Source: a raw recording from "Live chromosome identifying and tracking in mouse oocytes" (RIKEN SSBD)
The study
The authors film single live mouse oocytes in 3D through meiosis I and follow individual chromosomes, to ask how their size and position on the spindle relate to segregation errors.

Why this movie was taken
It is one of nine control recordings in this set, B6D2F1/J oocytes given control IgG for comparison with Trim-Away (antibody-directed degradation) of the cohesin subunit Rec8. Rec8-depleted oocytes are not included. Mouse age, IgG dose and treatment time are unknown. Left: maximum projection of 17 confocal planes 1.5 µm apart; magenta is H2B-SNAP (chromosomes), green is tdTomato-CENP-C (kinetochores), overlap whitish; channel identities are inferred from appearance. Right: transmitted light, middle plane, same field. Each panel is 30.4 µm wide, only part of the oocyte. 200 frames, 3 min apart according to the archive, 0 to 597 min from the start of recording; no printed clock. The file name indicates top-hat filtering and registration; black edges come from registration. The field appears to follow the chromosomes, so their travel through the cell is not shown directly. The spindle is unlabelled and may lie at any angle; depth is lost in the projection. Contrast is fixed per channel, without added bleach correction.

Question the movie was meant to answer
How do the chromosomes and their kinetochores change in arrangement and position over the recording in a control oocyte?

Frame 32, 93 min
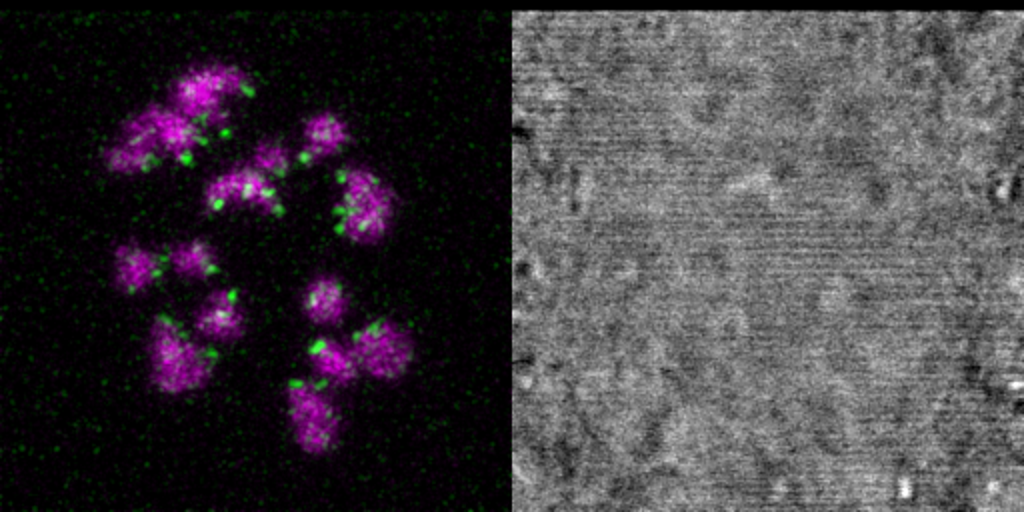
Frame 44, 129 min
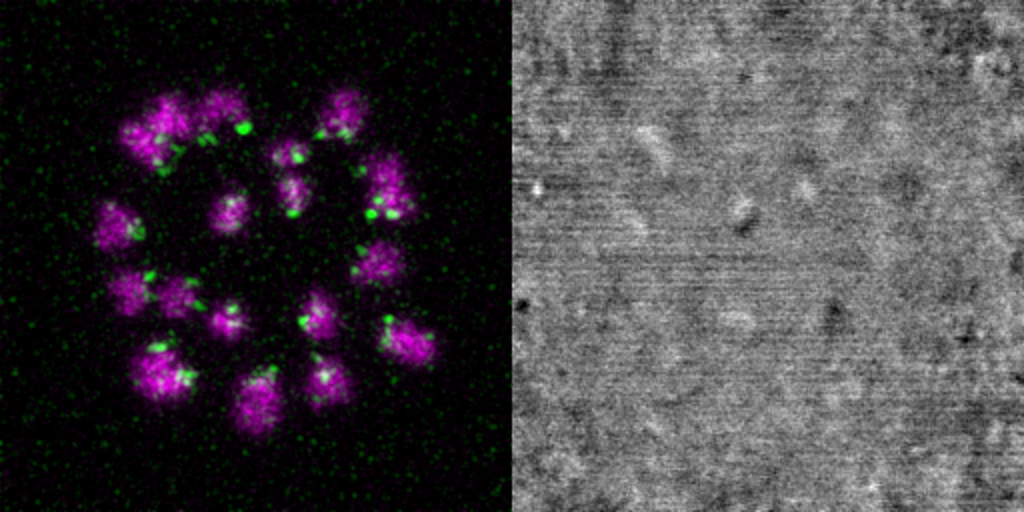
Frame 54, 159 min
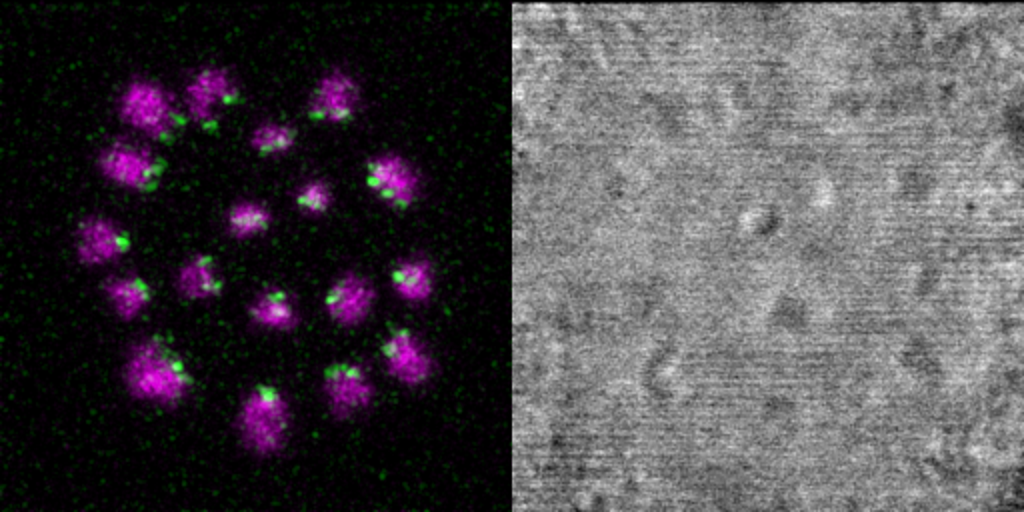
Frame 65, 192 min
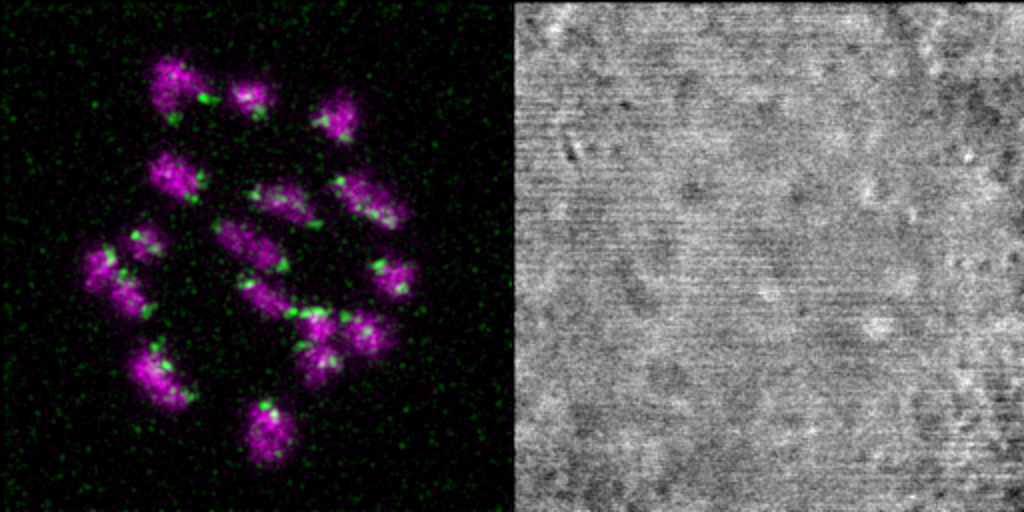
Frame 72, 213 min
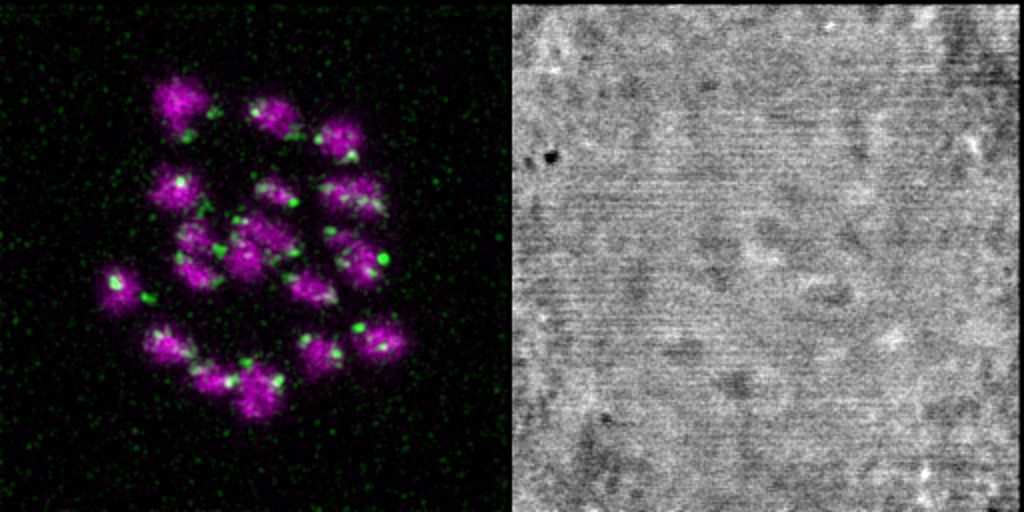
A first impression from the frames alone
Bivalents appear in transmitted light with opposite contrast, which may reveal depth lost in the projection. At 135, 153, 159 and 168 min, small transmitted-light bodies line up approximately with individual H2B-SNAP masses. The two upper inner bivalents look mainly bright, while several left and lower bivalents look mainly dark or dark-rimmed. Contrast of a refractile body often reverses on either side of focus (established optics), so these two inner bivalents may lie on one axial side of the array and the dark ones near or beyond the plane (inference). This bears directly on the shell-versus-belt question the notes leave open. Shape, size and filtering could also change the contrast.

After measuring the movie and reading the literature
Unlabelled egg chromosomes flip bright and dark
In one movie of a living mouse egg, individual chromosome pairs show up in ordinary transmitted light as bright or dark spots, and at least 5 of 18 followed pairs swap from one to the other, probably because of changes in focus or depth, although no depth measurement was available to test this.

What could not be tested comes first. The claim that polarity reports depth needs each bivalent's z position or a focus series, and neither is available. Depth is therefore an inference.

During prometaphase I the bivalents of a mouse oocyte move over a roughly spherical spindle to form a belt (PMC12457643); a maximum projection hides which are near or far. The bodies the first reader saw in transmitted light are real: contrast on H2B masses is 1.59 times that on shifted masks over frames 45-57, and the match recurs, more weakly, in 3 of 3 other movies. Of 18 tracked bivalents, 2 are clearly bright and 7 clearly dark. The second 'bright' inner bivalent is split into a bright and a dark side.

Polarity is not fixed. Ten of 18 tracks show both signs, but only 5 of 18 survive strict checks against track swaps, one of them the split body. This is largely confined to one oocyte and one period: later in the same movie it is 1 of 17 tracks, and in the three others 1 of 18, 0 of 5 and 1 of 8.

Defocus is the best explanation. In another oocyte a nucleolar vacuole is bright in frames 1, 6 and 11 and dark in between; in two of those three the nucleolar rim is also most blurred. At frame 50, 15 of 18 bivalents shift towards bright and 16 of 18 then step back. Bright-field optics predicts sign change through focus (PMC3928359). Against it, the nucleolar rim never reverses in two movies, peripheral texture shows no plane change at frame 50, though that test is weak, and an oblique shading is present.

Could processing have made this? The TL panel is one plane, so projection cannot create its contrast; projection does hide z and can merge overlapping H2B masses, which misplaces some tracks. Top-hat and display scaling, and my own high-pass filter, can add rims, but sign reversals of solid centres are unlikely from a fixed filter (inference). Registration could change which plane is shown and so create reversals without movement; this is not excluded. Averaging hides changes, so single-frame traces were used.

The inner bivalents have mixed polarity, so placing two of them on one axial side is unsupported, and shell versus belt stays open. Opposite flips fall at different times, so independent axial movement is only a possibility. The probable source paper (Takenouchi et al. 2024) could not be read. What is new is only the object: ordinary defocus contrast seen on single bivalents.

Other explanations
Noise or chance overlap: rejected (shift controls).

Track swaps: could explain up to 5 of the 10 flipping tracks; 5 of 18 survive the check.

Size or shape alone: below 5%; no correlation with H2B mass and signs change within a bivalent.

Bivalent reorientation or shape change: about 20% as the main cause of flips; untested, not excluded. It does not predict the frame-50 shift or the vacuole.

Relief/oblique shading: present but modest; the bright side tends to upper left (mean dipole -1.28, -1.36; sem 0.42, 0.53), strongest in #8 and #12. It may explain #8.

Whole-field focal change only: contributes (frame 50). Among strict flips within frames 45-57, #3 and #17 go - to + while #6 and #8 go + to -, though #6 and #8 change by frame 46 and #3 and #17 only at 50-55. The opposite directions are therefore not strictly simultaneous, and successive focal changes plus a non-monotonic response remain possible.

Rigid tilt: not supported (planar R2 0.14, p 0.31).

Filtering/processing: see full report.

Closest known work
Nearest opened: PMC3928359. Bright-field phase PSF of a bead, microtubules and bacteria; objects nearly invisible at focus, central lobe changes sign through focus, and the authors set a reference plane from the bright-to-dark transition. Same optics; differs in object and in having a calibrated z stage. What is left as new is only the object: individual meiotic bivalents changing TL sign in a live oocyte.
PMC12457643 (opened): same laboratory's H2B-SNAP oocyte imaging, spherical prometaphase spindle, chromosomes congressing along its surface to the prometaphase belt; the passages read do not use TL contrast.
PMC6065389 (abstract only): axial bright-field information used to classify cells.
PMC9160286 (abstract only): 3D refractive index from defocus intensity.
The searches found no report of TL sign changes of single bivalents.

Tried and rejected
Structure from motion for z: in-plane motion over frames 45-58 is individual (scale 1.02, rotation 0.2 deg, no dominant residual axis), not usable.
H2B brightness as depth proxy: median within-bivalent rho -0.11, uninformative.
Tilt (planar gradient): p 0.31.
Nearest neighbours with opposite polarity: early p 0.033, late p 0.49; one of several tests and open to halo effects, not claimed.
Peripheral texture as a focus monitor: r about 0.1-0.2 in all frames, too weak to detect a plane change and shows none at frame 50.
Other3 as nucleolus control: no clear nucleolus fitted after frame 1.
10 of 18 flipping tracks: reduced to 5 of 18 after identity checks.
'17 of 18 fall back after frame 50': replaced by the direct step, 16 of 18, because the earlier measure reused frame 50.
Per-bivalent patches in a check returned nothing; rerun as a check.

